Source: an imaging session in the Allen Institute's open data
# One familiar picture quiets the upper inhibitory network of mouse visual cortex

A trained mouse watched eight photographs that it knew well. All eight carried the same task meaning, and each flash of any of them briefly excited the inhibitory neurons of its primary visual cortex. Yet whenever one particular picture came up, four in five inhibitory cells near the cortical surface sank to a lower level of activity. They stayed there, through the blank gaps between flashes, until the picture was replaced.

The same network also rose and fell in ways that pictures and running did not explain, and in these swings a small set of cells moved the other way. How closely a cell followed the swings predicted how far the picture would lower it. The session therefore suggests an opposition within cortical inhibition, which the content of a scene can tip. Partway through, the mouse stopped working, and this showed how little of the arrangement depends on doing the task.

## The circuit and the experiment

Cortical inhibitory neurons come in several families. From other work, parvalbumin cells mainly restrain the cell bodies of excitatory neurons, and somatostatin cells restrain their dendrites. VIP cells mainly inhibit other inhibitory cells. Layer 1 holds further types, including NDNF cells, that inhibit the tips of dendrites. Because these families also inhibit one another, more visual drive can mean less activity for some of them.

Here the calcium indicator jGCaMP8s was expressed across inhibitory neurons of all families, in a female mouse aged four and a half months. Eight planes, 32 to 312 µm deep and 400 µm wide, were each imaged about 11 times a second. They yielded 443 distinct cells with usable signals. I call the 176 at 32–118 µm upper cells; judging by depth, they lie in layer 1 and the top of layer 2/3. The 107 at 268–312 µm are deep cells, and the rest lie between. No cell's molecular type is known. Activity is given as percent fluorescence above baseline (ΔF/F), and differences as percentage points.

The mouse was in the last stage of training on a change-detection task. A picture flashed for 250 ms every 750 ms, typically 14 times in a row, and licking when it changed earned water. The hour of flashes had five minutes of grey screen on each side, and a 30-second film was shown ten times at the end. For 33 minutes the mouse worked, catching 90 of 124 changes while licking at about 12% of repeats. Then it quit, and caught only 4 of the remaining 150.

Repeated flashes excited 87% of the cells and lowered 3%. Responses began about 50 ms after flash onset and were three times larger in deep cells than in upper cells (5.9 against 1.9 points).

## One picture lowers the upper cells for as long as it repeats

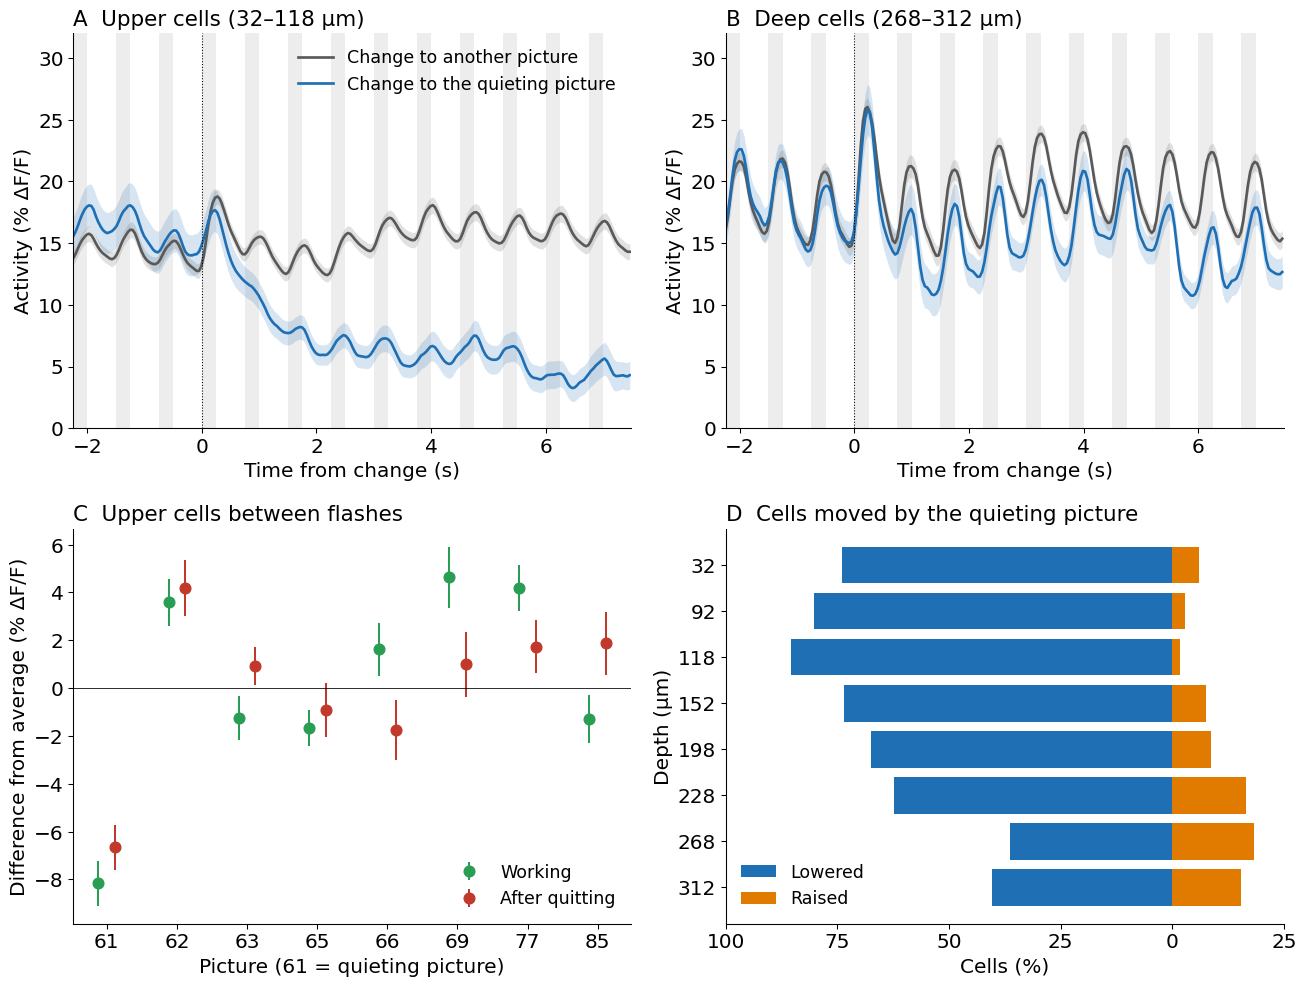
*Activity around a change in upper (A) and deep (B) cells; grey bars are flashes. C shows each picture's effect after allowing for running and licking. D shows significant effects by depth. Bands and error bars are standard errors in all figures.*

In the gaps between flashes, upper cells averaged 14.7% during seven of the pictures and 5.1% during the eighth, number 61 in the Allen set. I call it the quieting picture. After allowing for running, licking and slow drift, the difference was 8.4 points, about four times the upper cells' response to a flash. Across its 35 appearances, the picture significantly lowered 80% of upper cells and raised 3%. The effect faded gradually with depth, and about two thirds of the middle cells still fell. Among deep cells it lowered 38% and raised 17%, for a net fall of only 1.5 points.

Each flash of the quieting picture still excited the upper cells a little, so the main change was in the level on which those responses rode. Fluorescence fell halfway by the second flash and settled by the fifth. Much of that slowness probably belongs to the calcium signal. Firing estimated from the fluorescence had already dropped in the first gap, and overall it roughly halved.

Running does not explain the fall. While working, the mouse ran at 11.1 cm/s during this picture and 10.8 cm/s during the others, yet upper-cell activity was halved. She detected the picture well, on 11 of 13 occasions. The effect persisted after she quit, in much the same cells (correlation 0.75 between the two periods). She then ran less during this picture (10 against 16 cm/s), but at matched speeds the fall was still 12 points when running and 4 at rest. It was also several times larger in the upper cell bodies than in the tissue around them, which argues against stray light or background fluorescence.

The likeliest cause is some feature of the picture that either recruits inhibition onto the upper cells or withdraws their excitation. VIP cells in this area are known to prefer weak stimuli and to be suppressed by high contrast (Millman et al., 2020, eLife). They are also suppressed by familiar pictures in this task (Garrett et al., 2020, eLife). Here all eight pictures were familiar, so familiarity alone cannot single one out. The pictures themselves were not available, and I cannot say which feature matters.

## Fifteen cells move against the rest

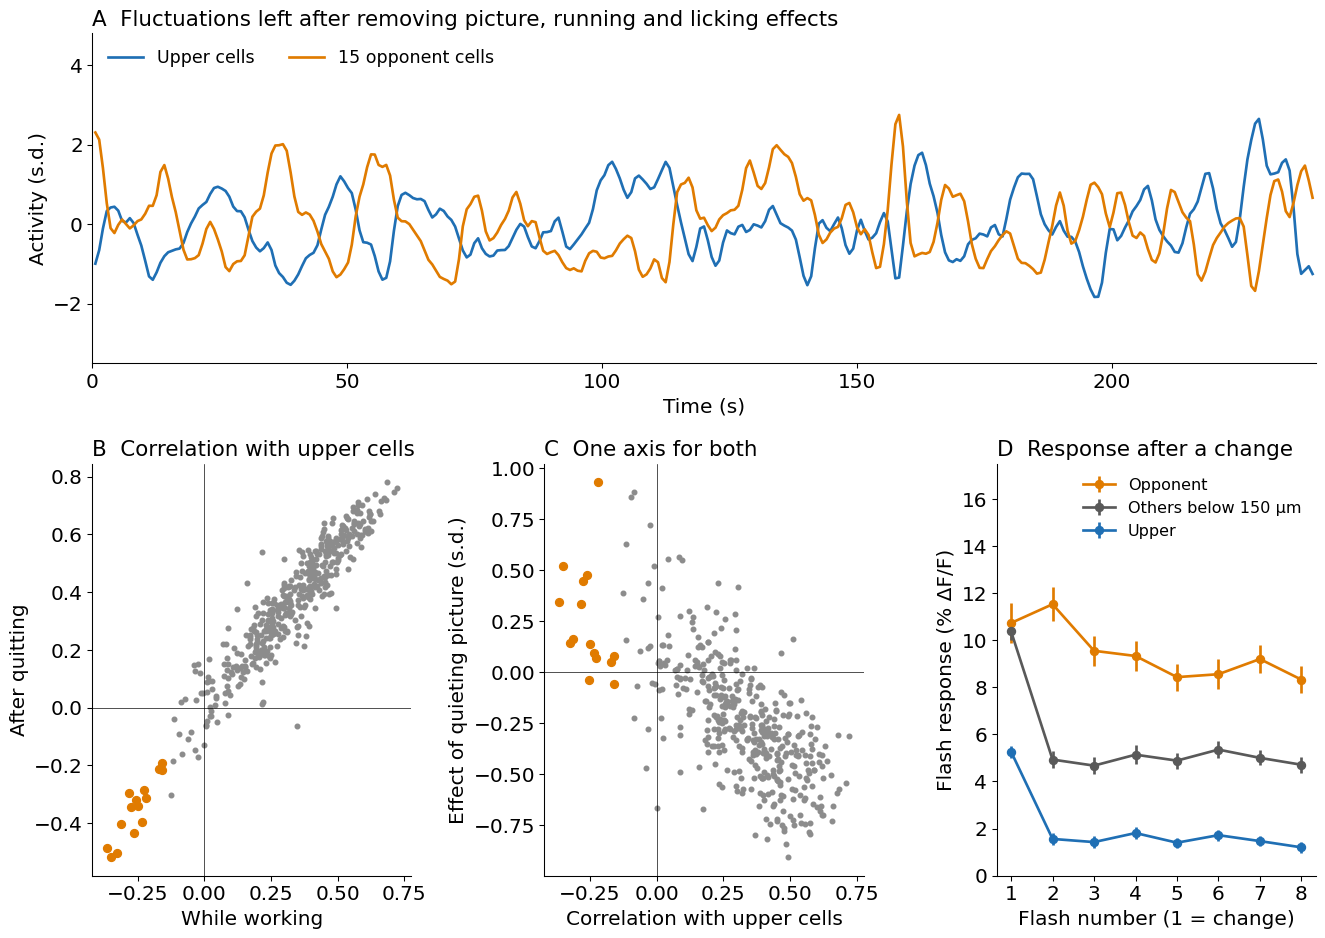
*A shows four minutes after quitting. In B and C each dot is a cell, with opponent cells in orange. D shows successive flash responses after quitting.*

The inhibitory cells fluctuated together even after the effects of pictures, running and licking were removed. The average pair had a correlation of 0.13, and a single shared pattern carried 17% of the remaining variance. The sharing was widespread: within a plane, correlation fell only from 0.17 for neighbours to 0.13 for cells over 300 µm apart. Each cell's coupling, meaning its correlation with the upper population in these leftover swings, was remarkably stable. Its value during work predicted its value after quitting with a correlation of 0.95.

Fifteen cells, about 3%, had coupling below −0.15 during work, a level that chance almost never produced. All fifteen were negative again after quitting. In that independent period their average swings correlated at −0.60 with the upper cells, whereas those of the other cells below 150 µm correlated at +0.77. These opponent cells lay scattered between 92 and 268 µm. Their swings lasted several seconds, and neither side clearly led.

Running raised both groups and so masked the opposition: after quitting, their total activity was uncorrelated. The opposition held, however, within periods of standing still (−0.47) and of running (−0.62). It was weaker but present in fluorescence with no background subtracted (−0.31), although the surrounding tissue moved strongly with the majority. Allowing for brain movement left it unchanged.

Opponent cells also responded differently to the flashes. They reached half their peak at about 150 ms, against 90 ms for other well-driven cells. Their responses to repeats were large, 8.2 points against 5.0 in other cells below 150 µm. They may also adapt less: a changed picture raised their fluorescence only 1.3 times as much as a repeat, against 2.1 times in those other cells and 3.2 times in upper cells. In estimated firing the three ratios were much closer, at 1.4, 1.5 and 1.7.

My guess is that they are somatostatin cells, which are driven by local excitatory neurons and could therefore respond late. Somatostatin and VIP cells inhibit each other, and in auditory cortex somatostatin cells strongly inhibit layer 1 NDNF cells (Abs et al., 2018, Neuron). A somatostatin subgroup in visual cortex is also known to be uncorrelated with network fluctuations (Knoblich et al., 2019, Nature Communications). However, the fifteen form the tail of a continuous distribution, so their number depends on where the line is drawn.

## The picture pushes the network along its own fluctuations

The more closely a cell followed the upper population's swings, the more the quieting picture lowered it (rank correlation −0.71; panel C above). The relation was just as strong when coupling was measured only during the other seven pictures. It was also just as strong among cells below 150 µm, so it is more than an effect of depth. At the far end, the opponent cells rose by 7.5 points during the quieting picture. Six of them rose significantly and none fell.

A simple reading is that the picture excites the opponent cells, which then hold the upper cells down. Two results show that this is incomplete. First, picture 66 raised the opponent cells about as much as the quieting picture did, by roughly 10 against 8 points above their average, yet it left the upper cells at their usual level. Second, the opposition depended on context. It was weaker during the film and the grey screen after the task (about −0.3 in each), and absent during the grey screen before the task. On both grey screens the opponent cells were far less active than during the flashes (6% against about 25%).

The upper cells may weigh inhibition from the opponent cells against their own picture-specific excitation. Alternatively, an unseen input may push the two groups in opposite directions. Shifts of gaze or pupil size could be such an input, and neither was measured here.

## The change signal outlasts the will to work

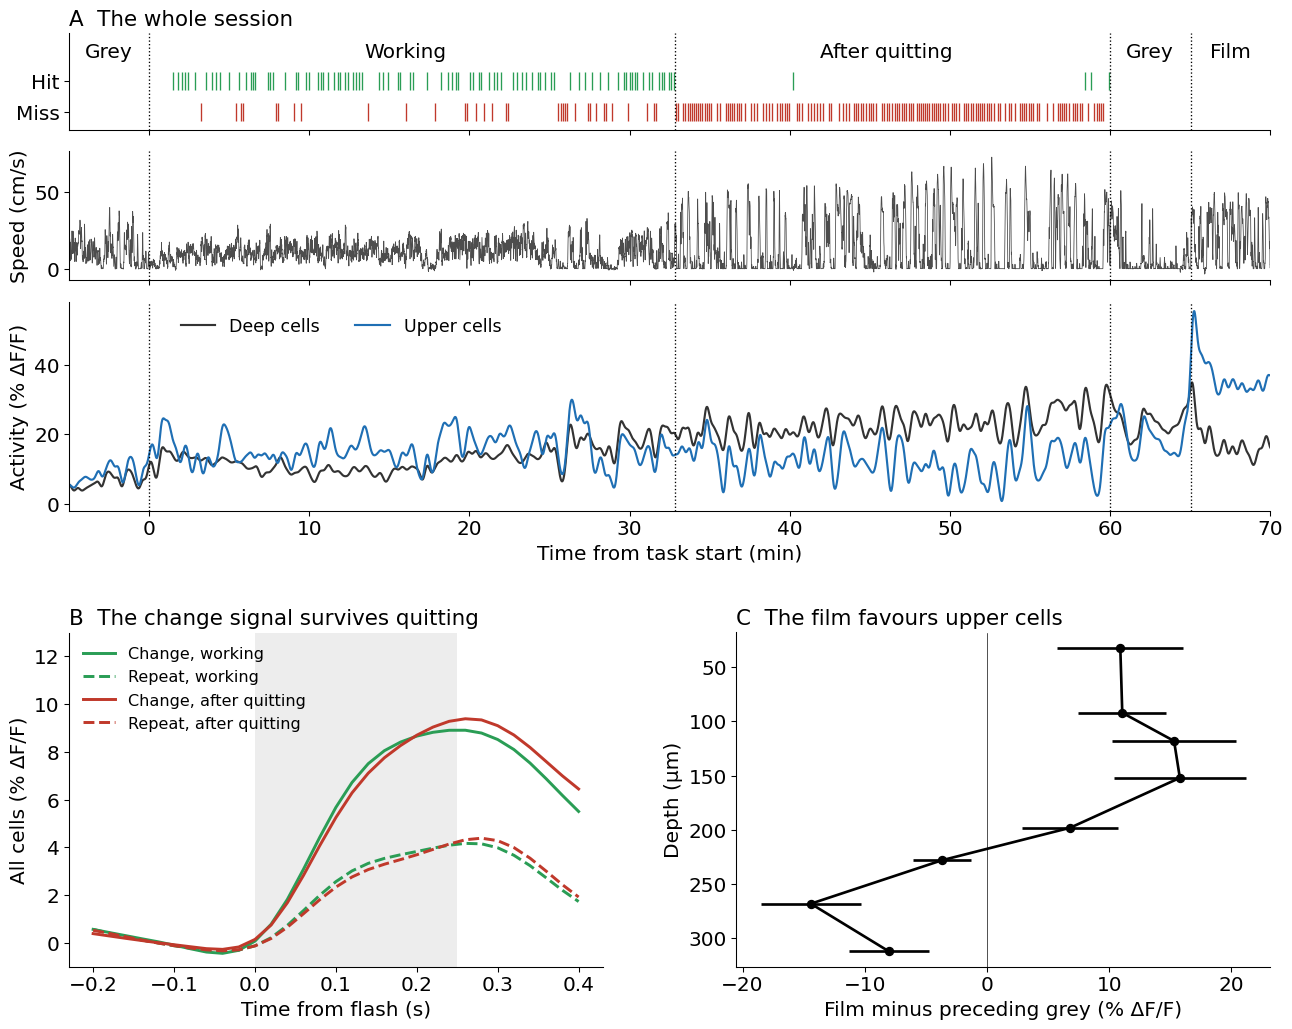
*A shows performance, running and smoothed activity; the slow rise of the deep cells may reflect drifting focus. B shows the population's flash response before and after quitting. C shows the film's effect at each depth, with rest and running weighted equally.*

Quitting changed the mouse's behaviour profoundly. While working she moved almost continuously and braked at each flash, by about 5 cm/s. Afterwards the braking shrank to under 1 cm/s, and she alternated between sprints and rests. Time spent still rose from 9% to 36%.

The population's response to a change hardly moved. During work, a changed picture evoked 8.3 points and a repeat 3.9. After quitting, the figures were 8.4 and 3.8. With the mouse ignoring the screen's offers of water, 55% of cells still responded significantly more to a change than to the flash before it, and only one cell responded less. She had therefore not stopped licking for lack of a change signal in these cells.

The extra response lasted one flash: after quitting, the second showing of a picture already evoked only 3.8 points. A slower memory was present too. Each doubling of the number of preceding repeats added 1.2 ± 0.3 points to the next change response. Whether the previous change had been rewarded made no detectable difference (0.3 ± 0.6 points).

Stimulus-specific adaptation of the excitatory inputs would produce this pattern. Inputs tuned to the repeating picture weaken, while the others recover and respond strongly when their turn comes. That account needs neither attention nor an expectation of reward.

## Running lifts nearly all cells, while the film favours the upper ones

After quitting, running raised 88% of cells and lowered 3%. Mean activity went from 6.5% at rest to 26% during running, and the response to a repeated flash grew from 2.8 to 4.4 points. This agrees with reports that locomotion raises VIP, somatostatin and parvalbumin cells together during visual stimulation (Pakan et al., 2016, eLife), probably through neuromodulation and stronger excitation. The alternation of sprints and rests also made the network look more synchronous, raising the average pair correlation from 0.20 to 0.33. With running, licking and picture effects removed, the rise was only from 0.11 to 0.14.

The film acted more selectively. Compared with the preceding grey screen, and balanced for running, it raised upper cells by 12 points on average and lowered deep cells by 11. The sign reversed at about 200 µm. The upper rise was uneven: the typical cell gained 5 points, and a fifth of the cells accounted for the whole net increase. Upper cells reached 63% while the mouse ran during the first showing, and settled near 35% by the fourth. Cells that the quieting picture lowered most tended to be those the film raised most (rank correlation −0.38).

This result is less secure than the others. The film came in a single block, and part of the contrast may reflect a shift of focus. Among the cells least sensitive to brain movement, the upper rise remained while the deep fall shrank or vanished. The upper rise is thus the firmer half. It may reflect the film's motion or its relative novelty, since novel pictures are known to drive VIP cells (Garrett et al., 2020).

## Inhibitory activity falls while the mouse drinks

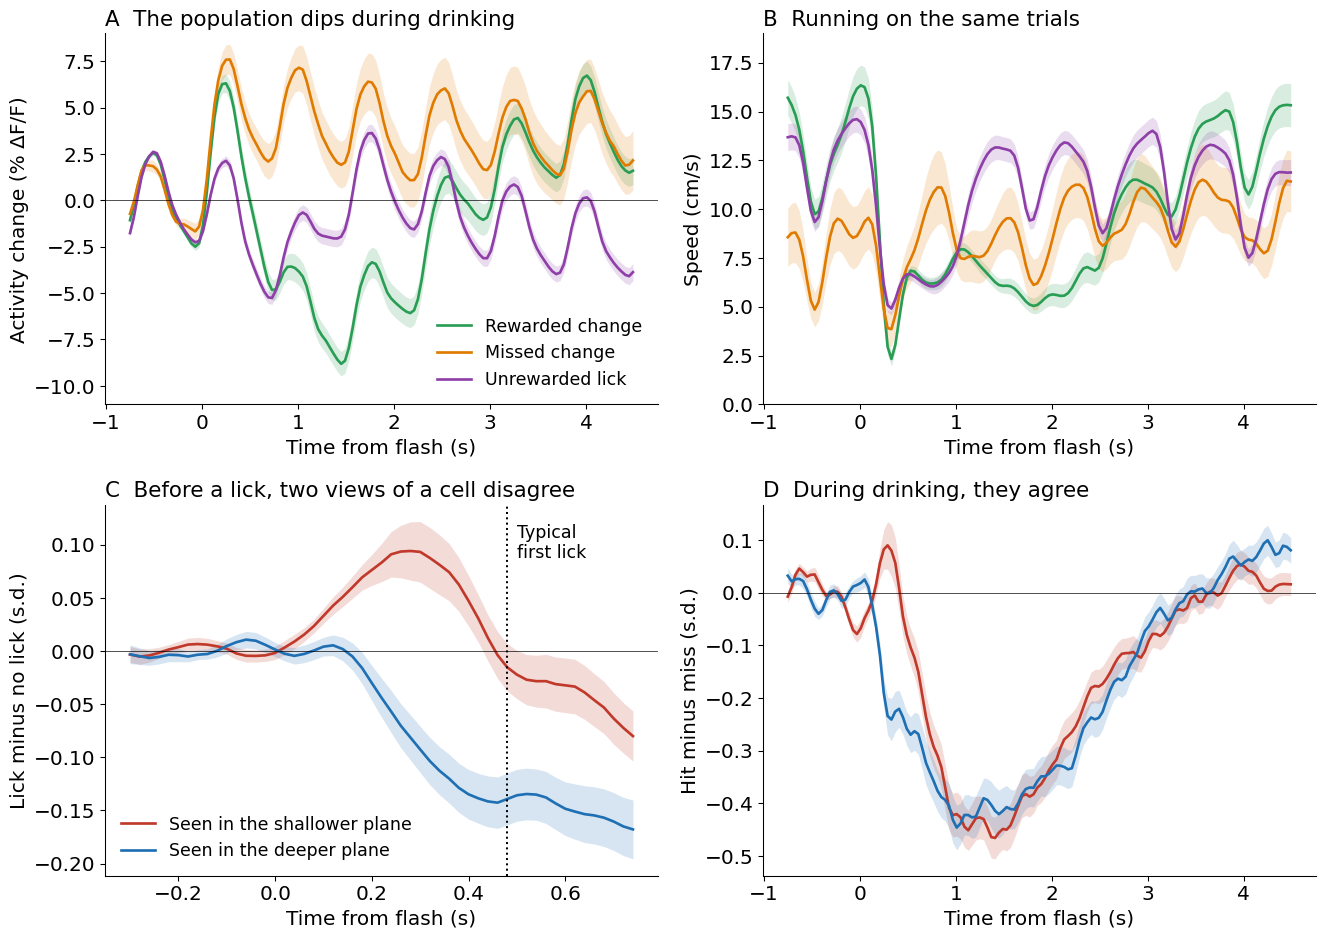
*A and B compare trial outcomes during work, with each curve in A measured from its own starting level. C and D follow 33 cells that each appeared in two neighbouring planes, in units of each trace's standard deviation.*

After a rewarded change, mean activity fell from 16.3% to 10.4% in the period 1 to 2.25 seconds after the flash. It recovered by about three seconds, as licking ended, and then overshot by about 3 points. During the dip, 71% of cells were significantly below their level before the change and 5% above it. Missed changes brought no dip, although they came when running was slower and activity was already low (10%). Unlike the quieting picture, drinking lowered upper, middle and deep cells alike, each by about 6 points. The opponent cells as a group did not fall.

The mouse slowed from 13 to 6 cm/s to drink, but the relation between speed and activity during work predicted less than a third of the dip. Unrewarded licks brought a smaller, briefer fall, which approached the rewarded one when the bout was long. The dip therefore seems to belong to the act of stopping and licking, and need not be a signal of reward.

Reward is known to activate most VIP cells across the cortex during early learning of an auditory task (Szadai et al., 2022, eLife). No such rapid, widespread activation appeared in this practised mouse, although VIP cells could not be singled out. My guess is that switching from locomotion to drinking withdraws a movement-related drive that wheel speed only partly captures.

## An apparent decision signal is mostly brain movement

Just before the mouse licked at an unchanged picture, 104 cells brightened and 143 dimmed. The split was clear about 200 ms after the flash, well ahead of the typical first lick at 480 ms. It recurred on correct detections, and it looked like two inhibitory groups announcing a decision.

Cells that appeared in two planes contradict that reading. A real change in firing must have the same sign in both views of a cell. Before a lick, the shallower view brightened on average while the deeper view dimmed, and the two agreed in sign for only 6 of 33 cells. Across all cells, the split also matched each cell's sensitivity to brain movement at other moments of the task (correlation 0.9). The tissue evidently shifted along the optical axis as the mouse braked and prepared to lick. A true decision signal may lie underneath, but this session cannot isolate one.

The twice-seen cells support the main findings. Their two views agreed in sign for 32 of 33 cells on the quieting picture, 32 on the change response, 32 on running and 31 on the drinking dip. These views were paired partly by their similar activity, but pairs matched by position alone also agreed at least 80% of the time.

## What this session suggests

In this one mouse and one patch of cortex, inhibitory cells carried a brief response to each flash, on top of a slower and often larger background level. A change doubled that response in fluorescence and raised it about 1.7 times in estimated firing. Running and drinking moved the background level in most cells together. Visual content redistributed it, most strongly near the surface and along a stable ordering of cells with a few opponents at one end.

If the upper cells are largely VIP and layer 1 types and the opponents are somatostatin cells, then the picture in view would help decide which kind of inhibition reaches the dendrites of excitatory neurons. That remains a hypothesis, because no excitatory cells or connections were recorded. It does make a direct prediction: molecular labelling of this tissue should find somatostatin in the late-responding cells that move against their neighbours.

